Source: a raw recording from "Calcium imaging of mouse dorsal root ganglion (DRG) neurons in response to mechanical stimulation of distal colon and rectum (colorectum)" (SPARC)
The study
Colorectum, spinal nerves and attached DRGs (T12 to S1) were removed from mice and kept in warm Krebs solution. The colorectum was stimulated mechanically, then chemically, to characterize the sensory neurons supplying it and locate them among the ganglia.

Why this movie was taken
One of many recordings made across ganglia, mice and stimuli; nobody chose it for what it shows, so it may be uneventful. It films an L5 ganglion (female, 21.7 weeks, zymosan group) in widefield. VGLUT2 sensory neurons express GCaMP6f (brighter when calcium rises); only a small share serve the colon. The stimulus, read from the file name, is fluid flow along the colorectal lining (mucosal shear); onset times are not recorded. Top: fluorescence as deposited, reduced in size. Bottom: same field, aligned, lightly smoothed, showing each spot's rise over baseline relative to its surroundings (black none, white 4%). It hides field-wide changes; focus shifts, movement or drifting debris can light it up, and rings or crescents are probably dust. 175 frames, 0 to 34.8 s, one kept in 12, so brief events can be missed. The scale is not recorded, and the record's frame rate does not fit this file.

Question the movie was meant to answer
Do any neurons in this ganglion change their calcium signal during mucosal shear, and if so where and when?

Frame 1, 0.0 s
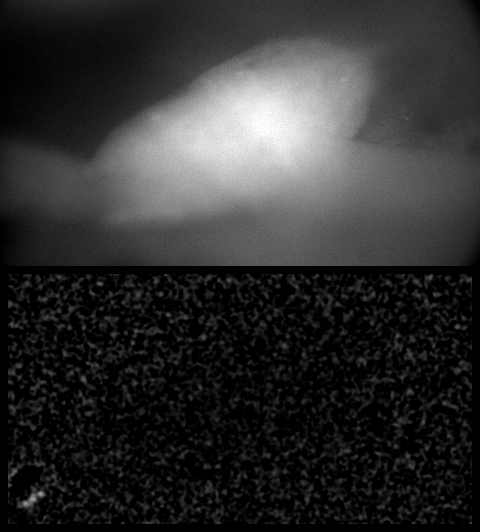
The L5 ganglion houses the cell bodies of sensory neurons whose axons run out to the periphery and in toward the spinal cord. It appears here as a swollen body tapering into nerve or root at its ends, brightest through its thick middle, where GCaMP6f-expressing VGLUT2 somata are probably stacked in depth. Single somata barely stand out because widefield light from many layers blends together, so the resting glow says little about firing.

Shear along the colorectal lining would deform mechanosensitive endings there. If their channels depolarize the ending to threshold, spikes travel to the ganglion, and where they invade the soma, voltage-gated calcium channels open and GCaMP6f brightens, typically rising fast and fading over about a second or longer. In mice, colonic afferents concentrate in thoracolumbar and lumbosacral ganglia, mostly T13–L1 and L6–S1, so L5 should hold few, and silence would be unsurprising. Zymosan may have sensitized those present.

At this moment the ganglion is quiet: the rise-over-baseline view shows only fine speckle across it, with no soma-sized spot standing out. The one strong signal, paired with a dark patch, lies off the ganglion body and is more likely debris or movement than a neuron. Whether shear has begun is unknown.

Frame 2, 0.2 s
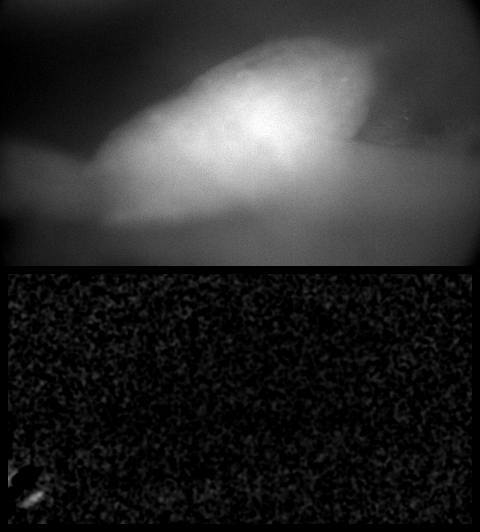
The L5 neurons remain quiet over these 0.2 s: no soma-sized spot rises above its surroundings anywhere in the ganglion, and its resting glow keeps the same shape. The faint speckle rearranges completely between the two moments and is a little weaker overall. A soma that had just fired would do the opposite, because GCaMP6f releases calcium slowly enough that a real rise should still be visible in the same place 0.2 s later. The speckle is therefore noise, not scattered small responses.

The paired bright and dark patch off the ganglion persists with a slightly altered outline, which still fits something shifting or drifting there better than a neuron. Silence this brief says little about shear sensitivity, since flow may not have started, and a few spikes in a deep soma could be lost in the blended light.

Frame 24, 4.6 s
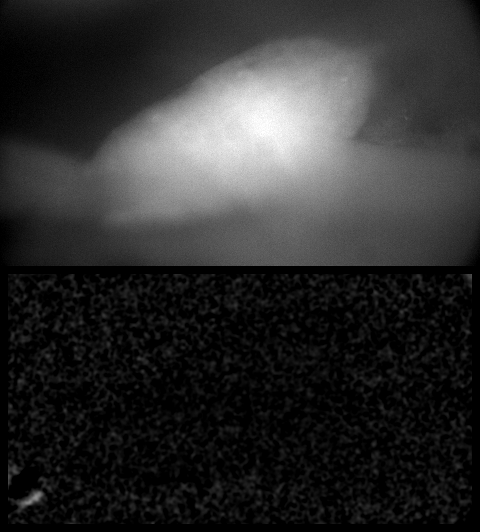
The L5 neurons stay at their resting calcium level for another 4.4 s: no soma-sized spot brightens and holds its place, and the ganglion keeps its outline and glow. This says more than the earlier 0.2 s of silence. A slowly adapting afferent firing throughout steady shear would probably keep calcium entering its soma and hold GCaMP6f up for seconds, and no visible cell does this. A short burst at flow onset, a deep soma diluted by light from its neighbours, or a stimulus that has not yet begun all remain possible. The speckle is fainter over the thick middle because brighter tissue gives less fractional noise, so that is not a sign of quieter neurons there.

The paired bright and dark patch off the ganglion persists, with only small changes in outline. It shows no rise and decay like a calcium transient, which strengthens the case for displaced material or debris.

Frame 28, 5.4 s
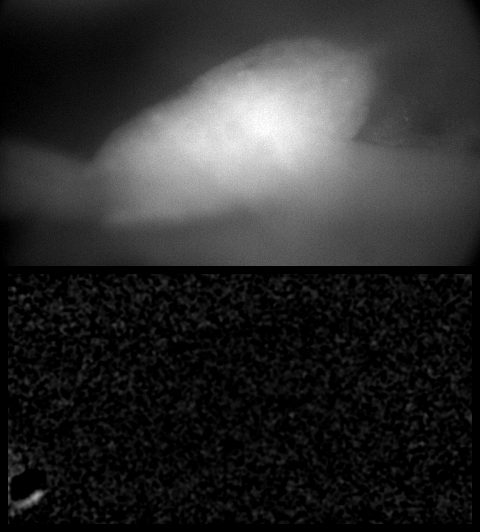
Shear flow probably begins in this interval, although no L5 neuron has answered yet. At 5.2 s the whole field dims in one step, by about 0.7% over the ganglion and 2.4% over the bath, a change the rise-over-baseline view hides. Because cell-free bath loses about as much light as the tissue, this is stray light changing, not calcium. In another recording of this ganglion, probably of distension, the same dimming marks four blocks of about 5 s in which the tissue is displaced, and 5 s steps from computer-controlled valves were used in such preparations [PMC6513768]. The dimming therefore probably marks the valve opening.

No soma-sized spot brightens and stays in place. Fluid would still need to reach the endings and drive spikes, so silence in the first 0.2 s is expected, and deep or weakly firing cells remain untested.

Off the ganglion, the dark patch widens while a bright crescent persists along one edge and a fainter glow spreads opposite. A neuron filling with calcium would brighten across its whole soma, so slipping debris fits better.

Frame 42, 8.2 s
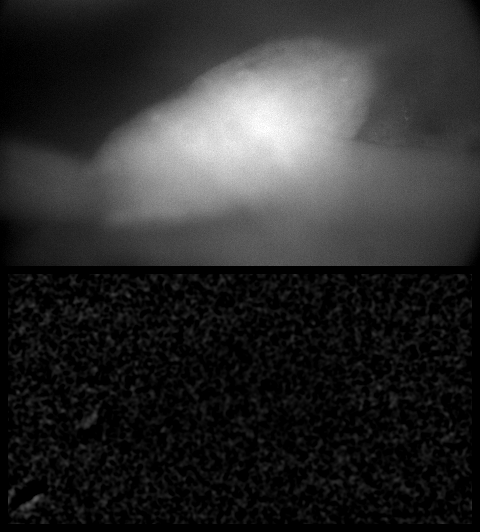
The L5 neurons still show no resolvable calcium response over these 2.8 s, although shear has probably been running since about 5.2 s. No soma-sized spot within the ganglion brightens and holds its place. Fluid must spread along the lining and deform endings before spikes can reach the soma, so a lag of a few seconds is plausible, and weak firing in deep cells could be missed.

A faint streak has appeared beside the sloping margin where the ganglion tapers into nerve or root, but it is probably not a sensory neuron. A small dark spot with a brighter rim preceded it by about a second, farther out from the tissue, and it has advanced toward the margin while changing shape. A soma is fixed among its satellite cells and would brighten in place, whereas a travelling dark-and-bright pair fits debris carried in the bath.

The older patch off the ganglion has shrunk to a slit and its bright rim has dimmed, reversing its earlier widening, as shifting material would.

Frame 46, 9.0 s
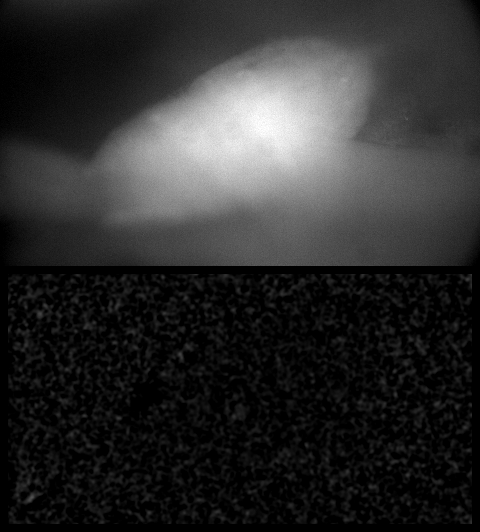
A first soma response is probably starting in the ganglion's thick middle, about 3 s after shear seems to have begun. A faint, roughly soma-sized spot rises from about 8.4 s, stands slightly above the speckle at 8.8 s and is still there at 9.0 s, whereas the noise rearranges between those moments. Staying in place suits calcium entering a fixed cell body as it begins to spike. The rise is well below the 4% ceiling, so chance or a slight focus change would be hard to exclude from this movie alone. However, a compact soma at the same place rises strongly in another shear recording of this ganglion, also about 3 s after the corresponding dimming, which makes a real, partly out-of-focus neuron more likely.

The streak at the tapering margin fades as a dark patch appears beside it, then moves over the ganglion toward its thicker part. This strengthens the reading of material drifting above the tissue and dimming the light beneath it, since a loss of calcium would not travel this way. A faint glow at the upper margin ahead of it is probably related. The old off-ganglion patch vanishes, then partly returns, unlike a decaying transient.

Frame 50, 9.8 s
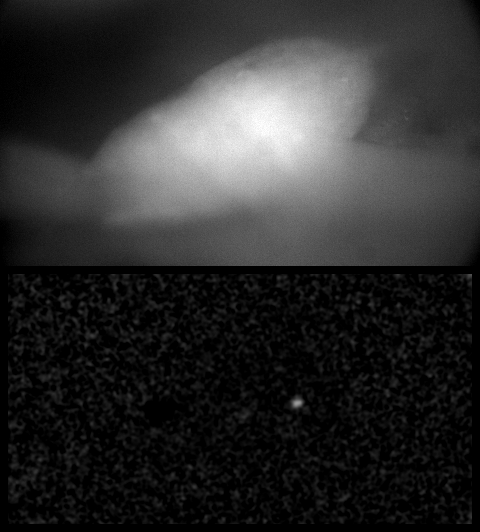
One sensory neuron in the ganglion's thick middle now fires clearly, giving the strongest soma response so far. Its cell body is at rest at 9.2 s, emerges at 9.4 s, then brightens by 9.6 s and a little more by 9.8 s, always as the same compact, round spot with no dark partner. That fits spikes invading a fixed soma and opening calcium channels. Continued growth over about 0.4 s suggests a train of spikes rather than one. Out-of-focus light from neighbours probably dilutes the rise, which stays within a few percent.

The burst starts about 4 s after the probable start of flow, so shear could be driving it. But this cell also gives one similar burst in each of two other recordings of this ganglion, about 10 s into another shear run and late in the second block of a probable distension run. Such loose timing suits spontaneous bursting at least as well.

The fainter candidate seen at 9.0 s stays slightly raised in its own place without strengthening. The dark patch continues drifting toward the thick middle, well away from the bright cell.

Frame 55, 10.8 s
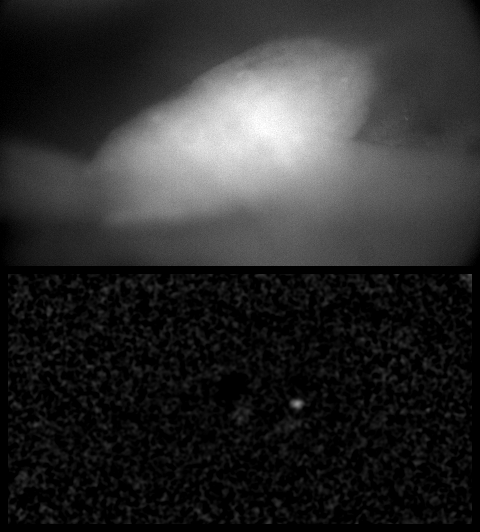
The active neuron keeps its calcium raised for another second, so its response outlasts a brief flash. Its soma stays compact and fixed in place; GCaMP6f peaks near 10.0 s, about 3% above its surroundings, and has begun a slow decline by 10.8 s. Continued but easing spiking probably supplies new calcium slightly more slowly than pumps and mitochondria remove it. Slow clearance from the soma after one burst could look similar.

Two fainter rises are now visible. One lies exactly where the 9.0 s candidate was and has grown a little, although the dark patch is passing beside it. It keeps its place while the patch travels, so it is probably a weakly firing, out-of-focus soma rather than part of the drifting material. The other is a broader glow close to the active cell, on the side toward the nerve trunk, and is still too weak to call.

The dark patch crosses from the tapering side into the thick middle. It dims whatever lies beneath it, so small brightness changes close to its path remain unreliable.

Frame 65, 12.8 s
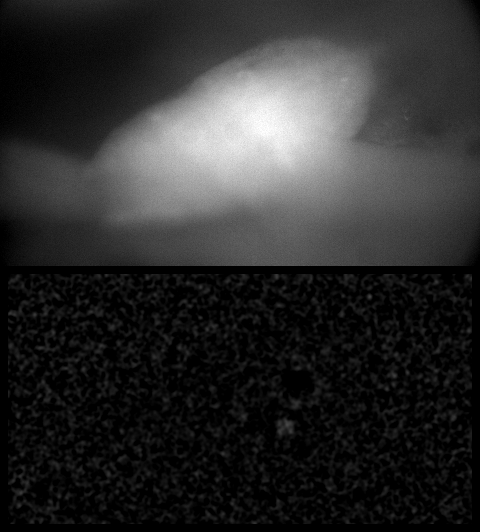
The active neuron is returning to rest as its spiking slows or stops and pumps and mitochondria clear calcium from the soma. GCaMP6f is still well raised at 11.8 s, falls visibly at 12.2–12.4 s, and is little above the speckle by 12.8 s, with the soma fixed throughout. It stays above half its peak for about 2.6 s, which fits a short spike train. The drifting dark patch passes about two and a half widths of the bright soma away and does not visibly cover it. In two other recordings with no such patch here, the same cell's bursts last about as long, so shading is not needed to explain the fall.

A second neuron meanwhile becomes active. A broader glow strengthens from about 11.4 s and reaches roughly half the first cell's amplitude by 12.8 s. It lies some three of the first soma's widths away, toward the nerve trunk, so the two cannot be the same cell. Its spread suggests a larger or deeper soma blurred by overlying tissue. The first cell falls while this one rises, so they are not firing together.

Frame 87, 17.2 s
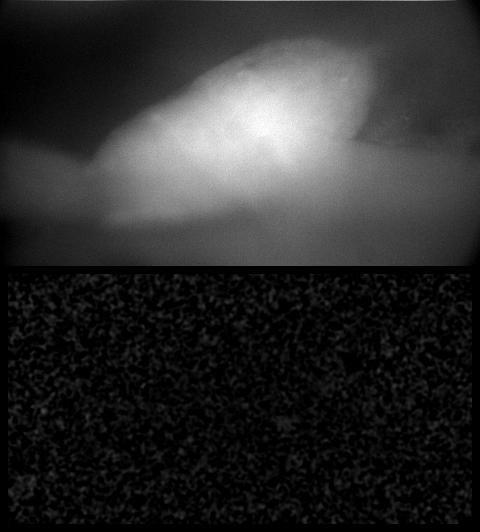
The second neuron keeps its calcium raised for about 3 s more, then drifts back toward rest while the first cell stays quiet. GCaMP6f marks the same broad soma, clearly apart from the first, through about 15.6 s, weakens by 16 s and is nearly lost in the speckle by 17.2 s. Slow or irregular spiking probably held calcium up, with clearance taking over once firing eased. Because flow is probably still running, the fall suggests adaptation or the end of a spontaneous bout rather than removal of the stimulus.

A third, much weaker rise probably joins nearer the blunt end. A small spot there is dulled as the dark patch passes beside it near 13–14 s, then stands out at about 15–16 s in one place. A soma at the same place rises weakly in another shear recording of this ganglion. The faint early candidate in the thick middle and another faint spot toward the tapering side also stay slightly above baseline, at a level seen only by averaging.

The drifting dark patch moves toward the blunt end and shrinks.

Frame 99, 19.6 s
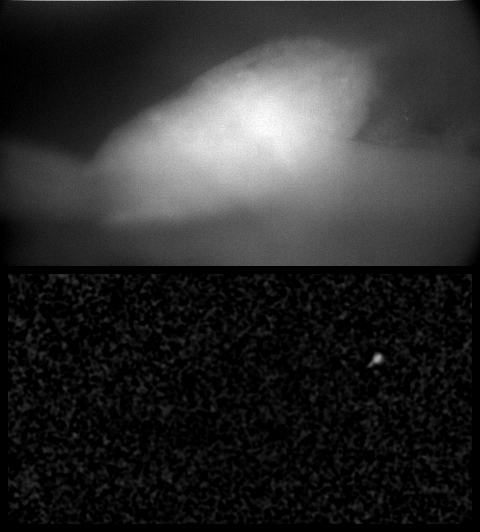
The second neuron returns to rest: its glow, still faintly present at 17.2 s, sinks into the speckle within about 1.5 s, as expected once spiking stops and calcium is cleared. The first cell also stays at rest.

The ganglion is probably not fully silent, however. Averaged over this interval, three fixed sites stay about 0.3–0.5% above their surroundings: the early candidate in the thick middle, one toward the tapering side, and one nearer the blunt end, where a faint patch surfaces at 19.2 s. All three are also raised during another shear recording of this ganglion, which suits weak, slowly adapting firing in out-of-focus cells while flow continues.

The bright spot at the blunt end is probably not another responder, although its round head and tail resemble a soma with its axon. It emerges near 18.8 s just ahead of the shrinking dark patch, and as the patch reaches the margin and disappears, the spot shifts outward and brightens. A fixed soma would not move. Drifting material that darkened the bright tissue could instead scatter light and look bright over the dim margin.

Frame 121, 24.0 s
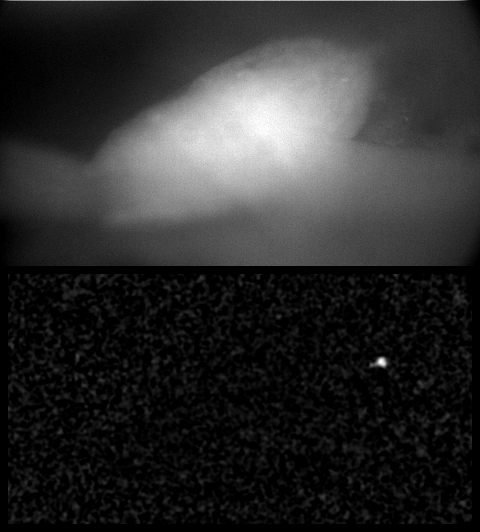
The two clearest neurons stay at resting calcium for a further 4.4 s. The drifting material has left the thick middle, so renewed strong firing there should be visible. Flow is probably still on, because the field has not regained the brightness it lost at 5.2 s, so their silence reflects adaptation or the end of a spontaneous bout rather than the end of shear.

The three faint sites in the thick middle, toward the tapering side and toward the blunt end keep a rise of about 0.4–0.5%, too small to see in single frames but above almost everywhere else in the ganglion. Slow, maintained spiking in out-of-focus cells would explain this plateau.

The bright spot at the blunt margin brightens by 20.4 s and then stays strong, which alone could suggest a tonically firing neuron at the edge. However, its head creeps slightly outward and then toward the nerve trunk, and its tail fades, returns and swings. An axon anchored in tissue would not pivot around its soma within seconds. Lodged material turning in the bath is more likely, so I still do not count it as a shear response.

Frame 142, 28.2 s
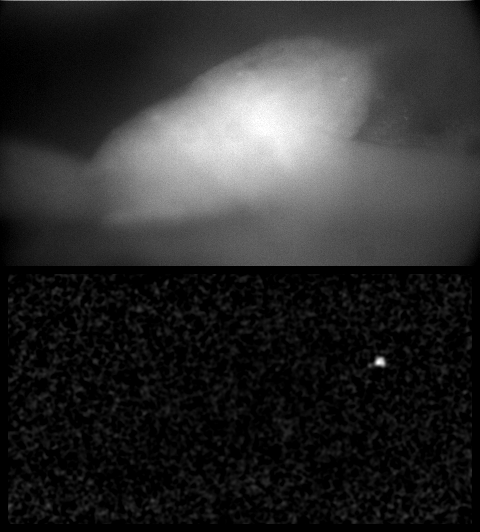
The second neuron fires again. A soft-edged rise begins near 25 s, is clear by 26.0 s, peaks at about 26.6–27 s and is weak by 28.2 s. It has the same place, width and amplitude as the cell active from about 11 to 17 s, so this is a repeat, not a new neuron. Rise and decay over about 3 s suit a spike burst followed by clearance, and no dark patch passes nearby to shade its surroundings.

Flow probably stops near 27.0 s, when the whole field, bath included, regains the brightness it lost at 5.2 s. The burst began about 2 s earlier, so the end of flow did not trigger it. Intermittent firing during steady shear or a second spontaneous bout both fit. The three faint sustained sites hold until about the end of flow.

The spot at the blunt margin stays bright and has stopped creeping outward, while its tail shortens to a separate fleck. It does not fall when flow seems to stop. Lodged material still fits best, but its steadier position makes a tonically active edge neuron slightly harder to dismiss.

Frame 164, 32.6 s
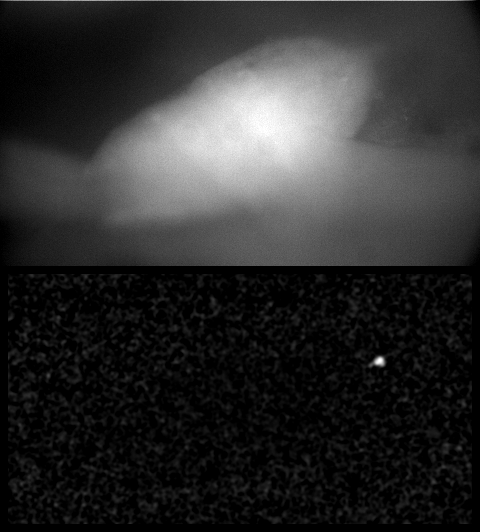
The L5 neurons settle back to rest now that flow has probably stopped. The second neuron's faint remaining glow disappears into the speckle by about 31 s and does not return, as expected once a spike burst ends and its calcium is cleared. The three weak sustained sites also sink, from about 0.4% before the end of flow to roughly 0.2% averaged over these seconds. In another shear recording of this ganglion, the same sites fall soon after the same whole-field brightening. A fall that follows flow in both runs is the best sign here that some cells were driven by shear, although each rise is small.

The spot at the blunt margin keeps its place, now for several seconds, but its outline keeps changing: the detached fleck rejoins it as an oblique tail by 32.6 s. A soma and its axon should hold one shape whatever their calcium level, so lodged material shifting in the bath remains the better reading. Its persistence after flow also argues against a shear-driven cell, although part of it sits at the 4% ceiling, which would hide a slow decay.

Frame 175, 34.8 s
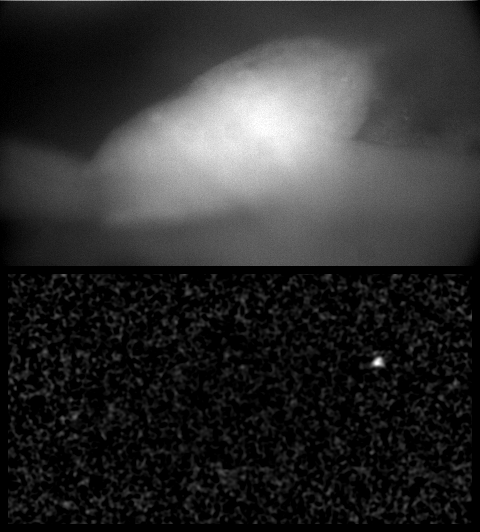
The L5 neurons finish the recording at resting calcium: no soma inside the ganglion brightens and holds its place over these 2.2 s, and the weak sustained sites are no longer distinguishable from their surroundings. Speckle strengthens abruptly at 34.8 s, but it does so across the bath as well as the tissue, where there are no cell bodies to fire. It is probably extra noise from less smoothing at the recording's end, not a late wave of activity.

The spot at the blunt margin stays bright but becomes a blunt wedge, its oblique tail gone by 34.8 s. That continued reshaping still favours lodged material over an edge neuron.

Overall, two neurons in the thick middle respond clearly, one with a single burst from about 9.4 s and one twice, from about 11 and 25 s. Three fainter sites stay slightly raised until flow seems to stop near 27 s, and it is these that follow shear best. In an earlier survey all seven L5 colorectal afferents were high-threshold distension cells and none was shear-sensitive [PMC6513768], so shear-driven neurons in L5 would be unusual, perhaps recruited by zymosan.

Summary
L5 sensory neurons signal colorectal shear only if it deforms their endings enough to trigger spikes. Spikes reaching the soma open calcium channels, brightening GCaMP6f until pumps and mitochondria clear the calcium. Flow probably ran from about 5.2 to 27.0 s, when the whole field, bath included, dimmed and then recovered in single steps, as it does around each block of a probable distension recording. Most visible neurons stayed at rest. One soma in the thick middle brightened from 9.4 s, peaked near 10 s at about 3% and was nearly at rest by 12.8 s. A separate, broader soma toward the nerve trunk rose from about 11.4 s, held until about 15.6 s, faded by 18 s and fired again from about 25 to 28 s. Three fainter sites stayed about 0.4% above their surroundings for much of the flow period and sank after it. The ganglion ended at rest. Material drifted over the tissue from about 8 to 19 s, and the bright spot at the blunt margin from 18.8 s is probably that material, lodged.

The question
The movie answers this partly. Two neurons in the thick middle show clear calcium rises at fixed somata: one at 9.4–12.8 s, the other at about 11.4–18 s and again at 25–28 s. Both are active within the probable flow period, but neither follows it closely. The first also bursts once, at other delays, in another shear recording and in a probable distension recording of this ganglion; the second is not clearly active in either. Three weak sites, in the thick middle (from about 8.4 s), toward the tapering side (from about 10 s) and toward the blunt end (from about 14 s), stay raised until about 27 s. They do much the same in the other shear recording and show no sustained rise in two probable distension recordings, so they are the best candidates for shear responses. The spot at the blunt margin should not be counted. Flow times are inferred, not recorded, and deep, weak or very brief responses may have been missed.

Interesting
1. The weak sustained sites follow the inferred flow in two recordings. They may be out-of-focus somata of slowly adapting, shear-sensitive afferents. In an earlier survey all seven L5 colorectal afferents were high-threshold distension cells [PMC6513768], so such cells would be unexpected, unless zymosan recruited silent afferents, as reported in mouse colorectum [PMC6288476]. Confidence is moderate, since each rise is under 1% here. Focusing on them during repeated flow with a recorded valve signal, in zymosan and control mice, would test this.

2. The brightest neuron gave one burst of about two to three seconds here and one in each of two other recordings, with no consistent delay. I suspect spontaneous bursting. Long recordings without flow, plus retrograde labelling from the colon, would show whether it needs a stimulus and whether it serves the colon.

3. The second neuron fired twice during one flow period, about 12 s apart, and the second burst began before flow seems to have stopped. Intermittent drive from the moving gut wall or spontaneous firing could both do this. Imaging gut movement together with the ganglion would separate them.

4. The spot at the blunt margin stayed bright for about 16 s, including after flow. Its arrival as the drifting dark patch reached the margin, and its absence from three other recordings of this ganglion, favour lodged material. Refocusing, rinsing the surface, then blocking spikes with tetrodotoxin and lidocaine would help decide: debris should move or persist, whereas a spike-driven signal should fall.

